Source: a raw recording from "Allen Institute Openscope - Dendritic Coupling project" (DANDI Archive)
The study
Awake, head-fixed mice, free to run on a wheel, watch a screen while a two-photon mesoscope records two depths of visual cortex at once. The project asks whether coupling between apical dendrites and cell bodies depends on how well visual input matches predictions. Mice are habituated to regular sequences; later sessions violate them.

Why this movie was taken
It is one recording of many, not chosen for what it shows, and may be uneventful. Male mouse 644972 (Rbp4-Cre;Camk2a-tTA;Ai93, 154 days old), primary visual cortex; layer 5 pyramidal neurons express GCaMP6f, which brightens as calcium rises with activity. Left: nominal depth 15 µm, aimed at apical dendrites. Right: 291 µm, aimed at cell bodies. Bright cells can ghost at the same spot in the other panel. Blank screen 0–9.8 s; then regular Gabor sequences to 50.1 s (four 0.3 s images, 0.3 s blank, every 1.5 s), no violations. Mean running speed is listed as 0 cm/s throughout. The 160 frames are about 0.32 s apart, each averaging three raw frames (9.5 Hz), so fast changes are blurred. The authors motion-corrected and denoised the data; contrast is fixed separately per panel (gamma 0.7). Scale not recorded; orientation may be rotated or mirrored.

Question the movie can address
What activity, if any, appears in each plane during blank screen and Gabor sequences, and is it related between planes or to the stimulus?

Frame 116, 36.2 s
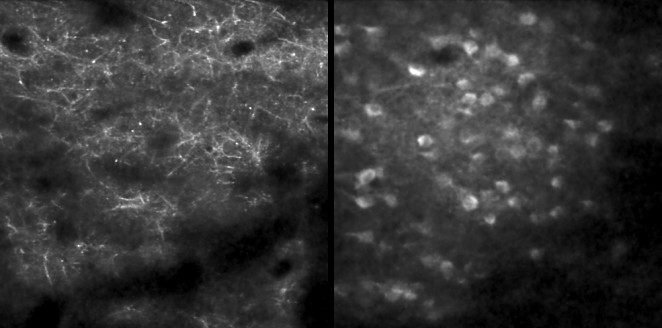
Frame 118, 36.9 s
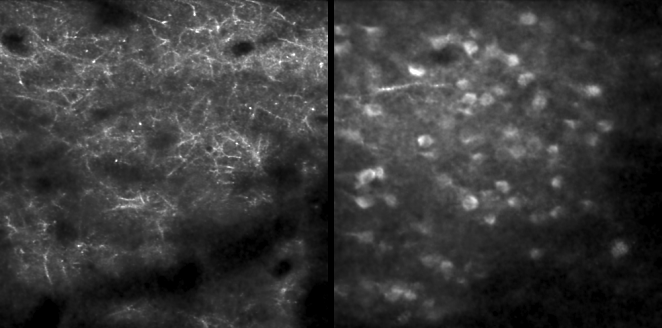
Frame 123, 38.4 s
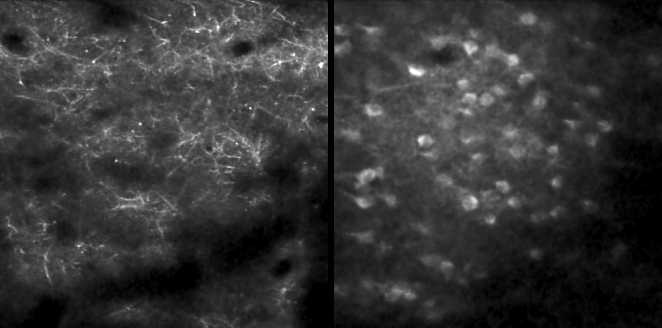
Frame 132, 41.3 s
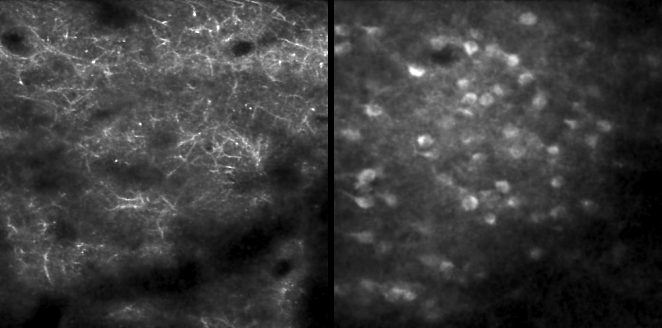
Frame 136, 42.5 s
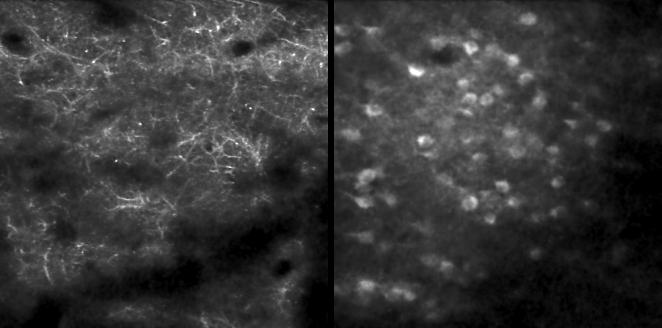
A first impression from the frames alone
A deep process, a soma-like body and fine branches flare together, unlike an earlier process-dominated event. Seen: at 36.9-37.2 s two aligned stretches of the process, a rounded body and finer branches brighten together, with no tuft flare. The body reaches roughly four times rest. At 10.1-10.4 s the process doubled with a much weaker change in the body. The body looks mottled at 37.2 s, so it may be a defocused soma or a knot of dendrites. Inference: one neuron with dendrite and soma engaged to different degrees, two cells, or one cell at slightly different focus. A process running so far within the plane is more likely a basal or oblique dendrite than an apical trunk.

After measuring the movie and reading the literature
Deep dendrite flares with and without neighbouring body
A thin nerve-cell branch deep in visual cortex lit up three times over two days, and the round body beside it joined in only once, so the two may be different neurons, but this recording cannot settle it.

The decisive test, tracing the process to its cell, cannot be run here, and one test went against my first reading: the event in question is not an unusual population burst. With the process and branches excluded, only 4 of 38 detected peaks begin in it, the chance median.

What is seen is solid. A straight process in the deep plane flares alone at 10.1-10.7 s, and again at 36.6-37.8 s, about one and a half times as strongly, together with a rounded body near its left end and fine branches. The apical plane shows no flare then, although the same test detects the clear flares at frames 113 and 152. The reader's account is right, except that in the first event the body had no detectable local change (-3 counts against +109). The 'four times rest' figure depends on the black level.

The same field was filmed the next day. The process flares a third time, as strongly as in the second event, and the mapped body position stays flat. So the body joins in 1 of 3 process events. In the first event, position, resting contrast and a rough focus index match the second, so focus does not readily explain the difference. The next-day absence is weaker, since that plane is nominally 4 um deeper and registration beside the body is less good.

Other measurements favour one neuron. The body was active once, and that once was with the process; it was never seen alone. The dissociation is therefore one-way, as expected if a dendrite can be active while its soma is quiet. Against that, 3 of 36 other active peaks also began in this event, so a chance meeting is not rare (8%), and in V1 layer 5 dendritic events are nearly always paired with somatic ones along the apical axis (PMC6974354). I put two neurons at about 60% and one at about 25%.

The body's signal rises before the process and decays more slowly. I draw no causal order: the authors' denoising and our averaging of three raw frames can shift onsets. They are unlikely to have created the process, which has the same shape on two days, and panel-wise contrast cannot create a body in one event only. Raw data were not checked, and the 50 s excerpts give just three events.

Untested: the parent cell, the branch type, the mechanism and any visual drive. All counts come from one process in one mouse. The record does not report it. The nearest paper opened, PMC6974354, already warns that overlapping neurites imitate local dendritic signals; nothing beyond an untraced candidate is left as new.

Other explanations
1) One neuron, with a dendrite able to be active without a detectable somatic signal: about 25%. For: 1 of 1 body events shares the process event; they are adjacent. Against: no body signal in 2 of 3 strong process events; in V1 L5, dendritic (tuft/apical) events are paired with somatic ones 98.6% of the time in PMC6974354, which also quotes 83.9% from another study.
2) The body is a clump of neurites or out-of-focus branches: about 8%. For: mottled at 118-120. Against: round, soma-sized, and resembles the mottled body at (287,247).
3) Axial position changes the ratio: about 5%. Against: resting contrast and proxy alike in both events; brief axial excursions at the event frames are bounded only by the uncalibrated proxy.
4) Denoising, frame averaging or crosstalk: about 2% for the flares themselves. These could shift onset order by a frame or more, so I draw no causal order from it.
Visual locking: not established with 3 process events.

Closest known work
Nearest: PMC6974354 (opened). Awake mouse V1 L5, soma/trunk/tuft; 98.6% of dendritic events paired with somatic ones; warns that dense labelling and overlapping neurites mimic local dendritic signals. Same: layer, area, confound. Differs: sparse labelling, reconstructed cells, apical axis. Left as new: nothing established; only an untraced candidate.
PMC10860604 (opened) and PMC10192216 (opened): same OpenScope lineage, ROIs tracked over days; no within-cell pairing.
PMC5504123 (opened): calcium in L5 basal dendrites during back-propagating spikes; identified branches, driven cells.
PMC6664352 (not opened; abstract): review on interpreting somatic, axonal and dendritic calcium.

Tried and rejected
Population burst as the cause of event 2: supported at first but dropped after the neurite peaks were removed. 'Each structure is active without the other': withdrawn, since the body was never active alone. First shift estimate returned exact zeros from a fixed mask; replaced by a check. A check used a wrong registration sign; redone in a check. A distant soma at (219,148) is the only far peak active in all 3 process events (0.04 expected if independent), but it fires strongly without the process next day, so it is unlikely to be the parent. In a check the 120.8-count rise within the next-day search box comes from the whole movie and is probably the edge of the ring soma; during the process event the maximum there is 1.6.

